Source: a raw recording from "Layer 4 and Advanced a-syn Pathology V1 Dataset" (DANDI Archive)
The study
Alpha-synuclein preformed fibrils, which seed Lewy-like aggregates, were injected into mouse primary visual cortex (V1). Neuronal calcium was imaged there in vivo, in layer 4 at 3-6 months after injection and, in other mice, at an advanced stage of pathology.

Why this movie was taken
It is one of many recordings collected to follow neuronal activity, and was not chosen for what it shows. Live Scnn1a-Cre:GCaMP8s mouse 1095, 4 months after injection; the file does not say whether it got fibrils or was a control. Two-photon imaging of GCaMP8s, targeted mainly to layer 4 excitatory neurons; it brightens when they fire and does not label aggregates. The run is labelled DG, read as drifting gratings; stimulus times are not stored. Left: fluorescence, fixed contrast. Right: same field, dF/F against each pixel's 30th percentile in this clip, 0% (black) to +87% (white); fine speckle is noise, embossed edges are tissue motion. The clip is a 60 s excerpt (raw frames 732-1331 of 1500, 10 Hz), 4 averaged per frame, so 0.4 s per frame and brief events are blunted. Frames were rigidly aligned, downsized and smoothed; bleaching was not corrected. Scale unknown; view may be rotated or mirrored.

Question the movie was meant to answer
Which cells in the field change in calcium signal during a visual stimulation run, when, and how are those changes distributed in space and time?

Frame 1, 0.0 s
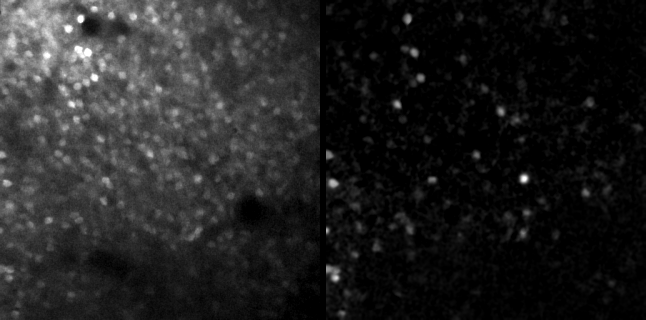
This is layer 4 of mouse primary visual cortex, a sheet of small, densely packed excitatory neurons that receive visual input from the thalamus and pass it mainly to layers 2/3. When one of these cells spikes, calcium enters through voltage-gated channels and binds GCaMP8s, which brightens and then dims as calcium is pumped out. In healthy mouse V1, such neurons are often orientation-tuned but intermingled, so a grating should recruit a scattered subset rather than a patch. The run probes which cells respond; alpha-synuclein aggregates could disturb this by impairing synapses or excitability, but this animal's treatment is unknown and aggregates are unlabelled.

Hundreds of somata are visible, and the round dark gaps between them are probably blood vessels, which lack indicator. The network is sparsely active as the clip opens: a few dozen cells at most stand above their own baseline, one strongly, while most neighbours stay quiet. The active cells are scattered, with a loose group near the paired vessels. Several cells there are bright in raw fluorescence yet only modestly raised in dF/F, so their brightness partly reflects high resting signal or expression. Whether a grating is on is unknown, and some signals may be decaying from earlier spikes.

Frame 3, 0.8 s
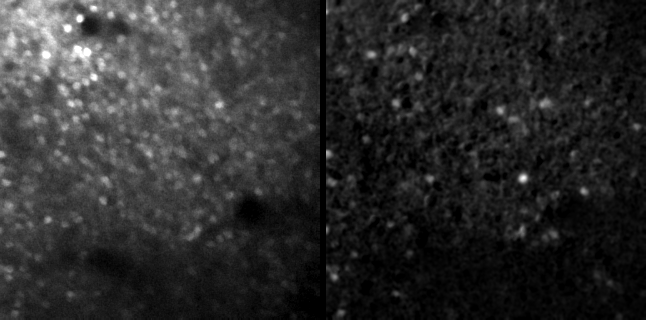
The network is changing which cells are active while its neuropil, the felt of dendrites and axons between somata, brightens. Some cells near the paired vessels and along one edge fade over 0.8 s, consistent with calcium clearance after earlier spikes, while another in that group is already climbing. A few others rise too, most clearly a neuron on the far side of the field from those vessels, which brightens step by step in raw fluorescence as well as dF/F, so it has probably begun firing. The strongest cell stays high, suggesting continued spiking or slow decay.

The diffuse rise is already present at 0.4 s and stronger at 0.8 s, about 10-13% in raw fluorescence over the main field and about 6% in the dim strip beyond the large vessel, where dF/F damping makes it look weaker still. It could reflect many small inputs and dendritic responses arriving together, from a grating onset or a change in arousal. Embossed edges at 0.8 s show that the tissue also moved, so part of that later rise, and some weak somatic changes, may be displacement rather than calcium.

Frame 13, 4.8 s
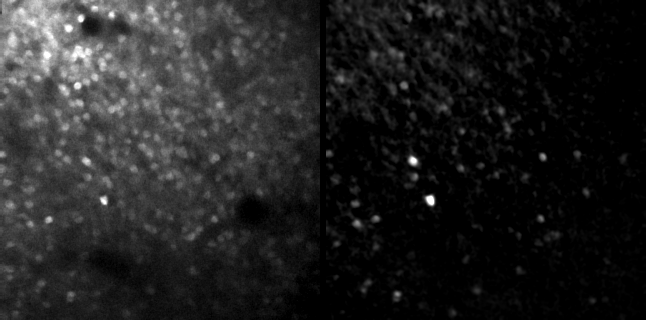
Activity passes from one small set of layer 4 neurons to another, with no single patch taking over. The strongest cell at 0.8 s loses about half its signal by 1.6 s but lingers at 20-40% until 4.0 s, so its main burst ends while some spiking or slow calcium clearance probably continues. A loose group near the paired vessels then rises. One member peaks at 2.0-2.4 s before dimming over the next two seconds, and a neuron directly beside those vessels peaks with it. From 2.8 to 4.0 s, scattered cells elsewhere brighten while the neuropil rises to its highest level so far; it then falls within 0.8 s, surviving mainly toward the paired vessels. By 4.8 s most cells have dimmed, but two neurons in mid-field, clearly up since 4.0 s, remain bright in raw fluorescence too, so they are probably still firing or only slowly clearing calcium.

Such turnover could reflect differently tuned cells following changing gratings, or spontaneous and arousal-related activity. Tissue motion from 2.0 to 4.0 s suggests the mouse moved, so arousal may contribute to the neuropil rise; paired bright and dark spots and streaks then are probably displacement, as may be the streaked signal remaining near the paired vessels.

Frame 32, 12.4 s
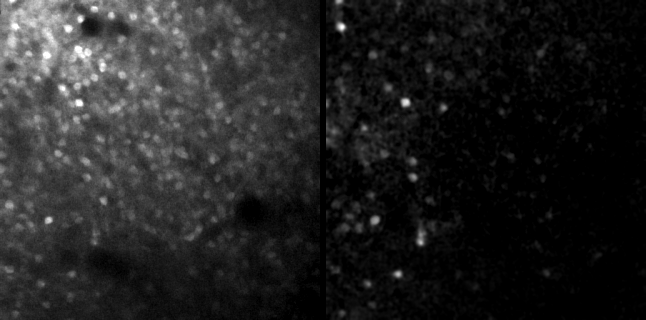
Layer 4 falls nearly silent and then recruits a different scattered set of neurons. The two mid-field cells dim by 6.0 s, and neuropil calcium falls with them. At 6.4 s neuropil returns and a few widely separated neurons brighten with it, peak at 6.8 s and mostly fade by 8.8 s, as brief bursts would. One of the mid-field pair climbs again from 7.6 s and is bright at 8.8 s, although the rest of the layer has sunk into a second lull, so it probably fired a second burst; it then declines.

From 9.6 s the neuropil brightens across much of the field without clear embossing, so this rise is more likely real calcium than the earlier ones, probably shared synaptic drive. A neuron below the group near the paired vessels climbs from 9.6 s, reaches about 80% by 10.8 s, holds that level to 12.0 s and is still high at 12.4 s, suggesting repeated spiking. By then the diffuse signal survives mainly on that side of the field. An elongated signal beside the dim strip may be a soma with an active process. This quiet-then-active alternation could follow gratings or arousal; without stimulus times, neither is established.

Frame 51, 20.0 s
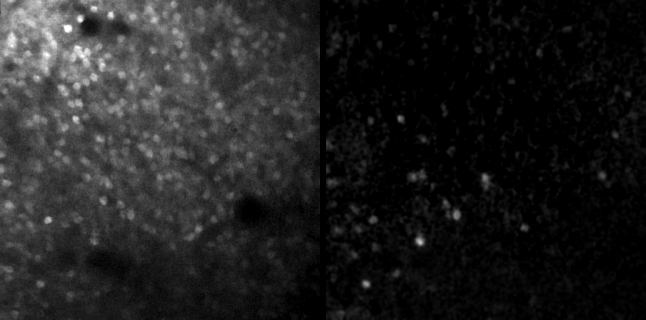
Layer 4 builds to a stronger but still scattered bout of activity, with a lull on either side. Neuropil calcium is below baseline almost everywhere at 13.2 s and again at 16.8 s, as it was at 5.6 and 8.8 s. Lulls have thus come roughly every 4 s, a regularity that repeated stimuli would produce more readily than arousal, though four are too few to settle it. The neuron below the group near the paired vessels dims by 13.6 s, is brighter than before from 14.8 to 16.0 s, and has largely faded by 17.6 s, which suggests renewed bursts rather than steady firing. A mid-field neuron peaks ahead of it, at 14.0 s, and declines sooner, so the two share only part of their drive.

At 17.6 s the neuropil brightens broadly around darker, soma-sized gaps, as shared synaptic input with little local spiking could produce; rims at the vessels warn that a focus shift may contribute. By 18.8 s most of the field is again at or below baseline, about as low as in the earlier lulls but off their rhythm, probably because this input was withdrawn, although a small depth shift could add to the drop. A neuron in the dim strip is nonetheless bright then. By 20.0 s a few mid-field cells rise, and the source of the earlier elongated signal brightens again, now compact like a soma.

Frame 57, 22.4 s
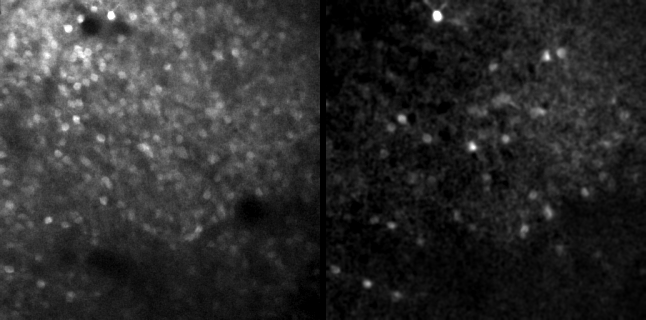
Layer 4 falls silent again, even more completely than at 18.8 s, then within 0.8 s recruits a new scattered set of neurons. The mid-field cells active at 20.0 s fade through 21.2 s as calcium clears. By 21.6 s almost the whole field is at or below baseline, probably because shared synaptic drive lapsed, although a drop this uniform could include a small depth or brightness shift.

One neuron beside the paired vessels runs against this: it rises from 20.8 s, persists through the lull, then brightens sharply at 22.0 and 22.4 s. Thin processes, probably dendrites, light up with it, suggesting strong spiking that carries calcium into them. At 22.0 s neuropil rises mainly on the side away from those vessels. By 22.4 s separate somata stand out, including a mid-field cell and an adjacent pair, as if shared input drove a subset past threshold. A grating onset or arousal could do this; a few bright-dark pairs suggest slight motion too.

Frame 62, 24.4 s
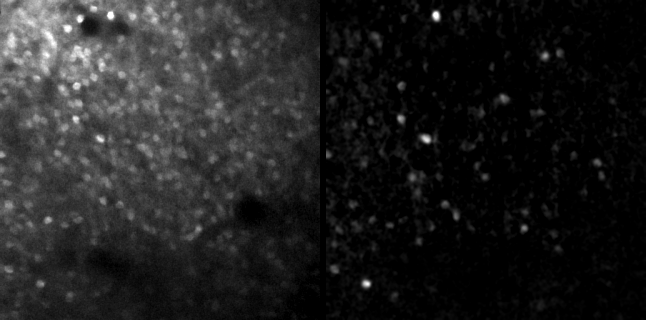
The recruited layer 4 neurons outlast the shared drive that probably triggered them. Neuropil stays raised until 23.6 s, mainly on the side away from the paired vessels, then drops sharply at 24.0 and 24.4 s, leaving mostly separate somata. Their timing differs: the mid-field cell active at 22.4 s fades steadily, one of the adjacent pair brightens until about 23.6 s before dimming, and another neuron climbs from weak to among the brightest by 24.0 s. A cell in the dim strip also brightens late. Continued rises imply new spikes, whereas the fading cells are probably clearing calcium.

The neuron beside the paired vessels stays bright while its processes fade by 23.2 s, as expected if thin dendrites, with more membrane per volume, clear calcium faster than the soma.

By 24.4 s the faint neuropil remains mainly on the opposite side. A curved edge emerging there in raw fluorescence suggests a depth shift, so this reversal may not be entirely neural.

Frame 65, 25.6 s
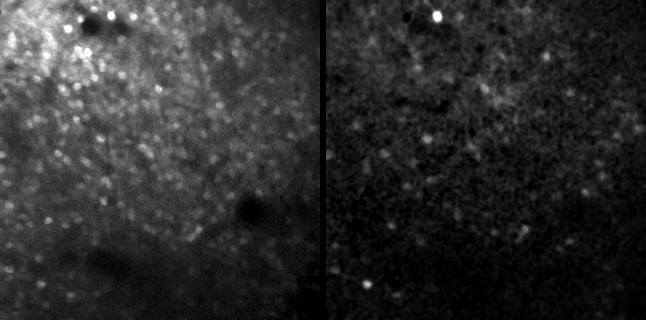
Layer 4 passes through another brief lull, then the shared neuropil signal returns within 0.4 s. At 24.8 s only separate somata remain above baseline. By 25.2 s diffuse calcium rises across most of the field around darker, soma-sized gaps, and by 25.6 s it is stronger toward the paired vessels, where a few new neurons also brighten. That order would fit renewed synaptic input recruiting a subset of cells, by a grating or arousal.

Focus probably contributes, however. The curved edge seen at 24.4 and 24.8 s fades as the neuropil rises, and two somata on that side lose most of their signal together by 25.2 s. This strengthens the earlier suspicion of a depth shift, so the lull, its abrupt end and those losses may be partly optical.

The neuron beside the paired vessels stays bright throughout, and faint processes reappear around it by 25.6 s, consistent with continued or renewed spiking. The dim-strip neuron also persists, while the bright mid-field cell declines gradually, as calcium clearance would produce.

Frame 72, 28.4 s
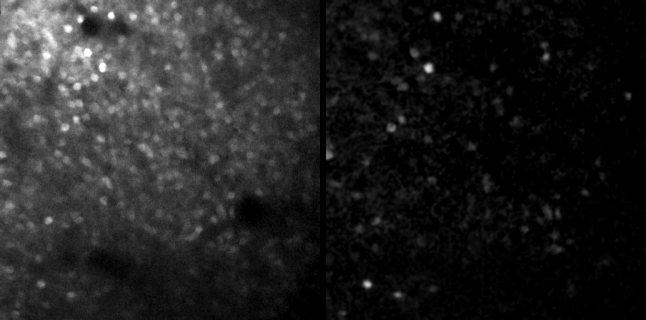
Layer 4 recruits neurons in two quick waves, then shared drive lapses. At 26.0 s, as neuropil calcium ebbs, new somata brighten, including one near the field edge opposite the dim-strip side. The neuron beside the paired vessels still fires strongly and a neighbour joins it, peaking at 26.4 s, losing about half its signal by 27.2 s and most of it by 28.0 s, as a short burst would.

From 26.8 s neuropil rises broadly again. A neuron below those vessels jumps within 0.4 s to among the brightest, and by 27.2 s a second edge cell lights up as the first fades. Two adjacent somata elsewhere also brighten, one peaking at 27.6 s. Such handovers between neighbours would fit intermingled, differently tuned inputs, though a grating change is unconfirmed.

Most then dim together, consistent with calcium clearance, while the dim-strip neuron persists. At 28.4 s neuropil collapses within 0.4 s everywhere except toward the vessel side; this abrupt, lopsided drop may partly be a depth shift. One mid-field cell nonetheless brightens as its neighbour fades, so some spiking probably continues.

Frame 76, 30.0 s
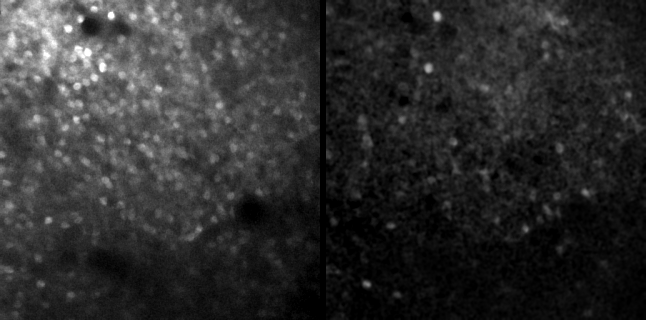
Layer 4 sinks into a lull of more than a second, about 4 s after the one at 24.8 s, then its shared neuropil signal returns within 0.4 s. From 28.8 to 29.6 s diffuse calcium is at or below baseline almost everywhere, leaving separate somata. The adjacent cells still up at 28.4 s fade together, as calcium clearance predicts. A neighbour of the bright neuron below the paired vessels rises by 29.2 s but is lost by 30.0 s, so some local spiking probably continues despite weak shared drive.

At 30.0 s neuropil calcium rises broadly, by about 15% across the main field and 10% in the dim strip, while only a few new somata stand out modestly. This fits synaptic input arriving before, or without, widespread spiking, from a grating or arousal. However, the vessels and several soma-sized spots near them appear darker than their surroundings, so a depth shift may contribute.

The neurons beside and below the paired vessels sag during the lull and rebound together at 30.0 s, from 40 to 65% and from 25 to 51%, suggesting that the returning drive made both spike again, whereas the dim-strip neuron had declined steadily until then and rises only slightly.

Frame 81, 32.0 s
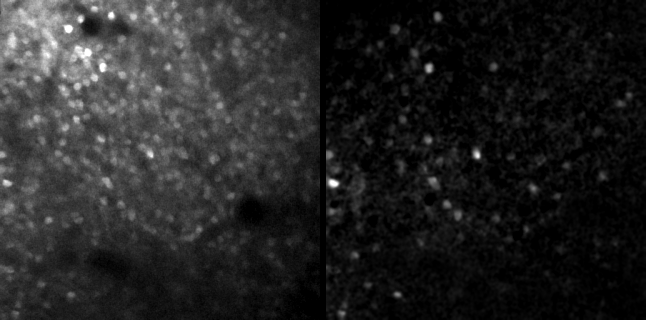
The broad input at 30.0 s is followed by a wave of firing in scattered layer 4 neurons, which then narrows to a few cells. Neuropil calcium ebbs by 30.4 s while somata begin to rise. By 30.8-31.2 s many separate cells across mid-field and toward both edges are bright, and diffuse calcium returns briefly at 31.2 s. This order strengthens the idea that synaptic drive arrived before most spiking, although whether a grating or arousal supplied it is unknown.

Timing differs within the wave: a cell by the large vessel peaks at 30.8 s, another farther into the field at 31.2 s, and both fade by 32.0 s, as calcium clearance predicts. An edge neuron climbs step by step, and a mid-field cell dips slightly then jumps at 32.0 s, bright in raw fluorescence too, so both probably kept spiking or fired again. The neuron below the paired vessels stays bright while the one beside them declines.

Neuropil falls sharply by 31.6 s, most on the side away from the paired vessels. The curved edge keeps much the same contrast through this drop, so withdrawal of shared drive is a likelier cause than a change of depth.

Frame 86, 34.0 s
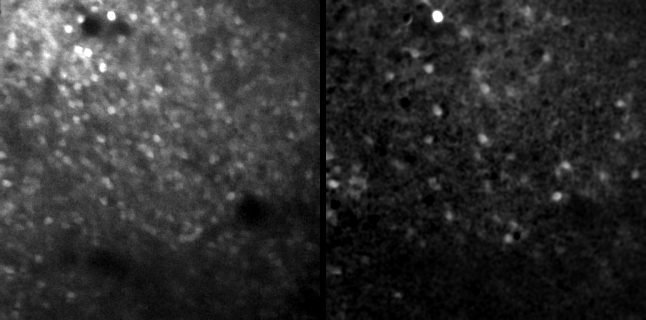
Layer 4 sinks into another lull, then a new set of neurons fires as shared drive returns. By 32.8 s neuropil calcium is below baseline almost everywhere, leaving a few fading somata; such uniformity may again include a depth or brightness shift. Lulls since 21.6 s have now come at about 24.8, 29.2 and 32.8 s, continuing the roughly 4 s spacing seen earlier, so a repeating stimulus looks a likelier pacemaker than arousal.

At 33.2 s the neuron beside the paired vessels jumps within 0.4 s to the strongest signal in the field and stays there. Thin processes flare with it, as at 22.0 s, suggesting another strong burst. Neuropil again rises first on the side away from those vessels, then spreads toward them by 34.0 s. The repeat is not confined to two moments about 11 s apart, since this neuron also brightened anew as the lulls at 24.8 and 29.6 s ended. It therefore seems to be driven again in successive cycles, more strongly in some.

The mid-field cell fades as a close neighbour rises, another handover. A cell near the large vessel and others farther into the field brighten by 33.6-34.0 s, while the neuron below the paired vessels holds at about half its peak, so it probably still spikes.

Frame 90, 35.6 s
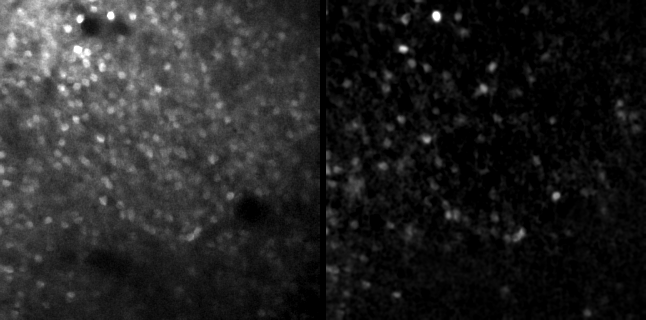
Layer 4 keeps changing its active cells while shared drive lasts, then loses most of the diffuse signal within 0.4 s. Two mid-field cells bright at 34.0 s dim by 34.8 s, as calcium clearance predicts, while another, only modest at 34.0 s, jumps at 34.4 s with a short process and then declines gradually over more than a second, probably helped by further spikes. A close neighbour climbs until 35.2 s, and a neuron below the paired vessels rises from 34.8 s and remains bright, so recruitment is staggered rather than one synchronous volley.

The neuron beside the paired vessels holds its high signal for over 2 s, suggesting sustained or repeated firing. The cell by the large vessel also persists.

At 35.6 s neuropil calcium drops almost everywhere, with a remnant mainly toward the vessel side. Synaptic drive probably lapsed. The curved edge did sharpen in this interval, but mainly at 34.4 s, more than a second before the loss, so a depth shift is a poor explanation for the drop itself. It may still colour the elongated signal beside the dim strip.

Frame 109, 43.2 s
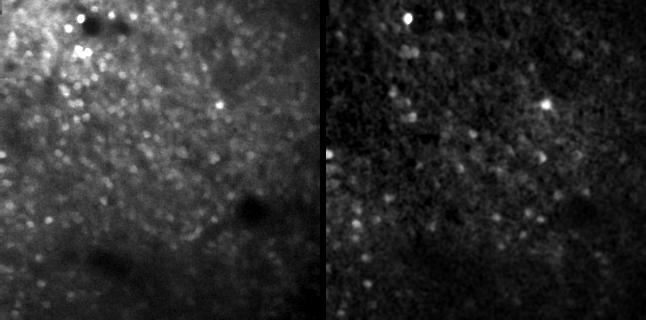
Layer 4 falls nearly silent, rebuilds, and its strongest firing passes from one neuron beside the paired vessels to one below them and then to another across them. From 36.0 to 37.2 s neuropil calcium is at or below baseline almost everywhere. The long-active neuron dims by 38.0 s, as calcium clearance predicts. A neuron below the vessels takes over, climbing from 37.6 s to among the field's highest signals by 38.4-39.6 s before fading after 41.6 s. The cell across the vessels, briefly up at 36.0-36.4 s, rises again from 38.4 s and stays strong to 43.2 s, which implies sustained or repeated spiking.

Neuropil returns in mid-field and toward the vessels by 37.6 s and spreads by 39.2 s with scattered somata. The curved edge stays visible during this rise, so a depth shift is unlikely to explain all of it; renewed synaptic drive probably contributes. Streaks at 40.8 s suggest motion. A shallower lull follows at 41.6 s.

By 43.2 s a neuron on the far side, modest at 39.2 s, becomes one of the brightest, in raw fluorescence too. Short flanking signal is probably its dendrites, suggesting a strong burst. Other somata and neuropil rise with it, so a grating or arousal may have renewed shared input.

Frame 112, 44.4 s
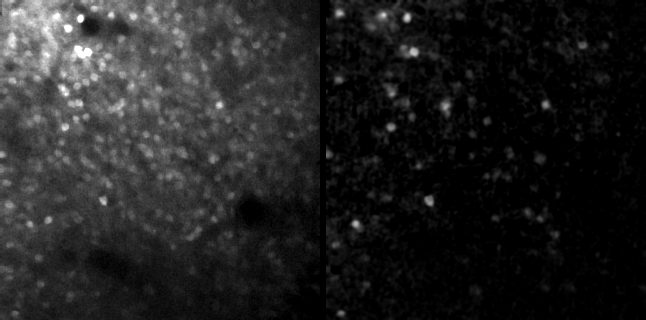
Layer 4 hands firing to a partly new set of neurons as its shared drive lapses. The far-side cell holds until 43.6 s and then dims, its flanking signal fading ahead of its soma, consistent with calcium clearance after a burst. The strong neuron beside the paired vessels stays high through 44.0 s and drops only at 44.4 s, so it probably kept spiking longer. A neuron near the opposite edge flares at 43.6-44.0 s and then fades, and a mid-field cell flares at 43.6 s and is nearly gone by 44.4 s, so it probably fired only briefly.

Other cells start later: one below the paired vessels stands out from 44.0 s, while another farther down and a mid-field soma with an adjoining process strengthen by 44.4 s, implying new spikes.

Neuropil calcium then collapses within 0.4 s, most completely away from the paired vessels, where several somata rise. Local input may persist there, but embossing at 44.0 s shows motion, so displacement or a depth shift may exaggerate this lopsided loss. A changing grating or ebbing arousal remain possible causes.

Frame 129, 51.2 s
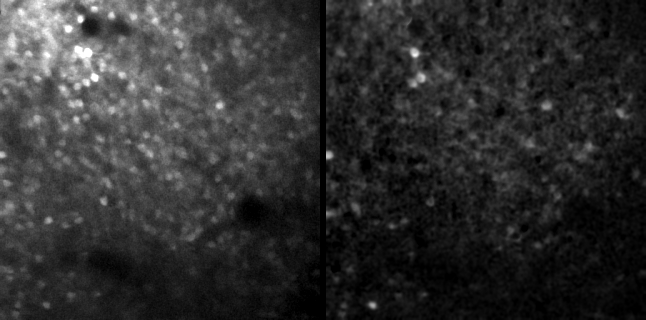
Layer 4 cycles through a short bout of firing, a deep lull and a slower rebuild. At 45.6 s, late in a lull that began at 44.8 s, only a few somata stay up, but by 46.8 s neuropil calcium has returned with scattered cells. A mid-field neuron, faint at 45.6 s, becomes the brightest and then decays through 48.8 s, as one burst followed by calcium clearance would. The mid-field soma active at 44.4 s stays up through the quiet frame to 46.8 s, so it was probably spiking without strong shared drive.

By 48.0 s diffuse calcium is below baseline nearly everywhere. Neuropil then rises broadly from 49.6 s with few strong somata. Three cells near the paired vessels, two of them adjacent, start to climb at 50.0-50.4 s and are bright only by 51.2 s, again suggesting drive before firing. The curved edge remains visible at 50.0 s, so depth alone probably does not explain that rise, though darkened vessels at 51.2 s suggest some shift. A dim-strip neuron dips at 48.8 s and then brightens again, implying renewed spiking. Lulls near 45 and 48 s keep to the roughly 4 s spacing seen before, which points to repeated stimulation more than to arousal, though without stimulus times it cannot be confirmed.

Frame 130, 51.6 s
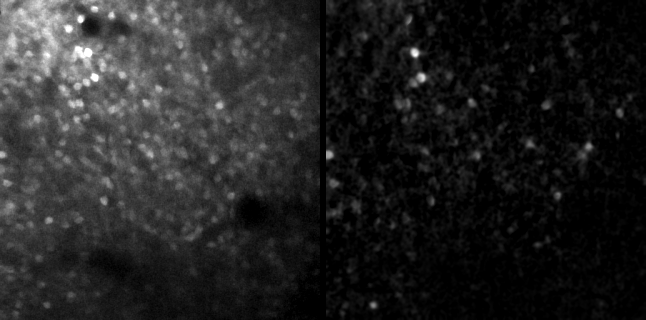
Layer 4 loses its shared drive within 0.4 s, while several neurons it may have recruited stay active. Neuropil calcium falls to near baseline across most of the field, with a faint remnant mainly on the paired-vessel side. Against it, the upper of the three cells bright at 51.2 s strengthens. The adjacent two diverge, one holding or brightening as the other dims, so they probably do not share all their input.

A few mid-field somata, barely above the diffuse signal before, now stand out, as do a cell by the large vessel and a close pair below the three. Because these cells hold or gain signal while their surroundings darken, new spiking is likely in some. The brighter mid-field neuron and the dim-strip neuron instead dim, consistent with calcium clearance.

The curved edge changes little as neuropil drops, so a depth shift is not the obvious cause of the loss, though a small one could still bring some somata into focus.

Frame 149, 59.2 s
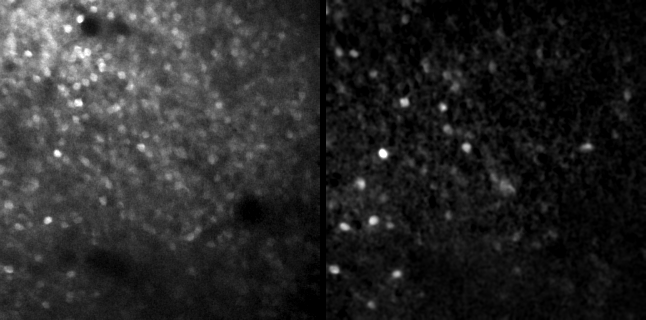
Layer 4 passes through two more lulls, and one neuron starts firing strongly before and during the second. At 52.8 s calcium is at or below baseline almost everywhere. Neuropil returns broadly by 53.6-54.0 s with only modest somata, again consistent with shared drive arriving without much spiking.

A neuron below the paired vessels, barely evident at 55.2 s, climbs from 55.6 s and becomes the brightest in the field as neuropil falls again at 56.8 s. It stays bright to 59.2 s, so it probably kept spiking, helped by inputs its neighbours lack. A cell nearer the vessels builds from 53.6 s, is strong at 56.8-58.0 s, then fades as calcium clears. The second lull, centred near 57.2 s, follows the first by about 4 s, the spacing that has recurred through the clip.

A mid-field neuron joins by 57.6-58.0 s as neuropil partly recovers. After a brief dip, neuropil surges across the field at 58.8 s, and by 59.2 s several cells in and beside the dim strip strengthen. Recruitment thus remains scattered and staggered. The lopsided loss at 56.8 s and straight-edged dark band at 58.0 s probably include motion or depth shifts. A repeating grating fits the timing better than arousal, but it is not shown.

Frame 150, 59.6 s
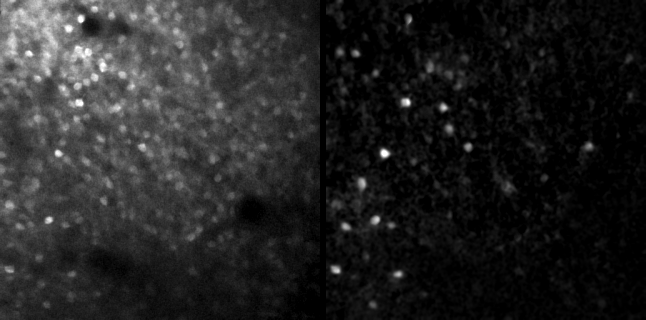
Layer 4 keeps almost the same scattered set of neurons active as its diffuse calcium ebbs slightly, so this 0.4 s brings little new recruitment. The strongest neuron, below the paired vessels, stays bright in raw fluorescence too, and a cell nearer those vessels holds or brightens slightly, probably through continued spiking. The mid-field neuron that joined by 58.0 s dims, as do a cell in the dim strip and the diffuse patch toward the large vessel, consistent with calcium clearance. A soma beside the paired vessels rises modestly, but the field has also shifted slightly sideways, so displacement may explain that gain and the small changes in cell shape.

The clip thus ends as it began, with sparse, intermingled activity. Neuropil has risen and fallen about every 4 s throughout, and new somatic firing has clustered in the rising part of that cycle. A repeating grating is the likeliest pacemaker, but without stimulus times no response can be assigned to a particular grating, and nothing here shows whether alpha-synuclein pathology alters the pattern.

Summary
Layer 4 excitatory neurons receive thalamic and local input; spiking brings in calcium that brightens GCaMP8s, which dims as calcium is cleared. Throughout the minute, small scattered sets of neurons fired while most stayed quiet, and membership kept changing within seconds. Neuropil calcium, probably largely shared synaptic and dendritic activity, rose and fell with a period of about 4 s. Lulls came near 5.6, 8.8, 13.2, 16.8, 21.6, 24.8, 29.2, 32.8, 36.5, 41.6 (shallow), 45, 48, 52.8 and 57.2 s, with an extra one at 18.8 s. New sets of neurons followed, notably at 22.0-22.4, 30.8-31.2, 33.2-34.0 and 43.2 s. Some cells showed brief bursts followed by decay; others held their signal for seconds, as the neuron beside the paired vessels did after 33.2 s, suggesting sustained or repeated spiking. At 59.6 s activity was again sparse and intermingled. Tissue motion and possible depth shifts make the size of some neuropil changes uncertain, especially the uniform drop at 21.6 s.

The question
The movie answers this partly. It shows which neurons change and when, to within 0.4 s: a mid-field cell at 0.0 s, the neuron beside the paired vessels at 22.0-22.4 and from 33.2 s, a far-side cell at 43.2 s, and one below the paired vessels from 56.8 s. Active somata are scattered and recruited in staggered order, while neuropil changes are broad and sometimes lopsided (away from the paired vessels at 22.0 and 33.2 s, toward them at 4.8, 12.4 and 56.4 s). Their timing is not random: new somatic firing, measured against each cell's own surroundings, clusters in the rising part of the 4 s cycle. Such a fixed period points to the stimulus sequence rather than to arousal alone. The movie still cannot say which grating was shown, which cells were tuned to it, or whether treatment mattered, because stimulus times and treatment are missing.

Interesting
First, the 4 s rhythm is probably the grating cycle. A run from the same mouse a month later has the same 4.0 s period in neuropil and somata, whereas another run from this mouse at 4 months shows no clear rhythm. Confidence is moderate to high that the rhythm is real and moderate that gratings set it; stimulus logs, blank trials, and running and pupil records would settle it.

Second, neuropil calcium sometimes rose before most somata were bright (30.0 then 30.8 s; 49.6 then 51.2 s). Input may build before neurons reach threshold. Over the whole clip, somatic onsets came with the neuropil rise or up to 0.4 s after it, too close for this frame rate to order. In layer 2/3, neuropil responds to gratings more reliably than nearby somata [PMC5519560]. Confidence is low to moderate; faster imaging of thalamic axons and somata would test it.

Third, the neuron beside the paired vessels rose at much the same point of the cycle at 1.6-2.0, 17.6, 22.0, 25.2, 30.0 and 33.2 s, but with very different strength, strongest after the deep lull at 21.6 s and at 33.2 s. It may respond to several gratings with a preference among them, or its gain may change with brain state. Confidence is low to moderate; direction-sorted trials across the full recording would distinguish these.

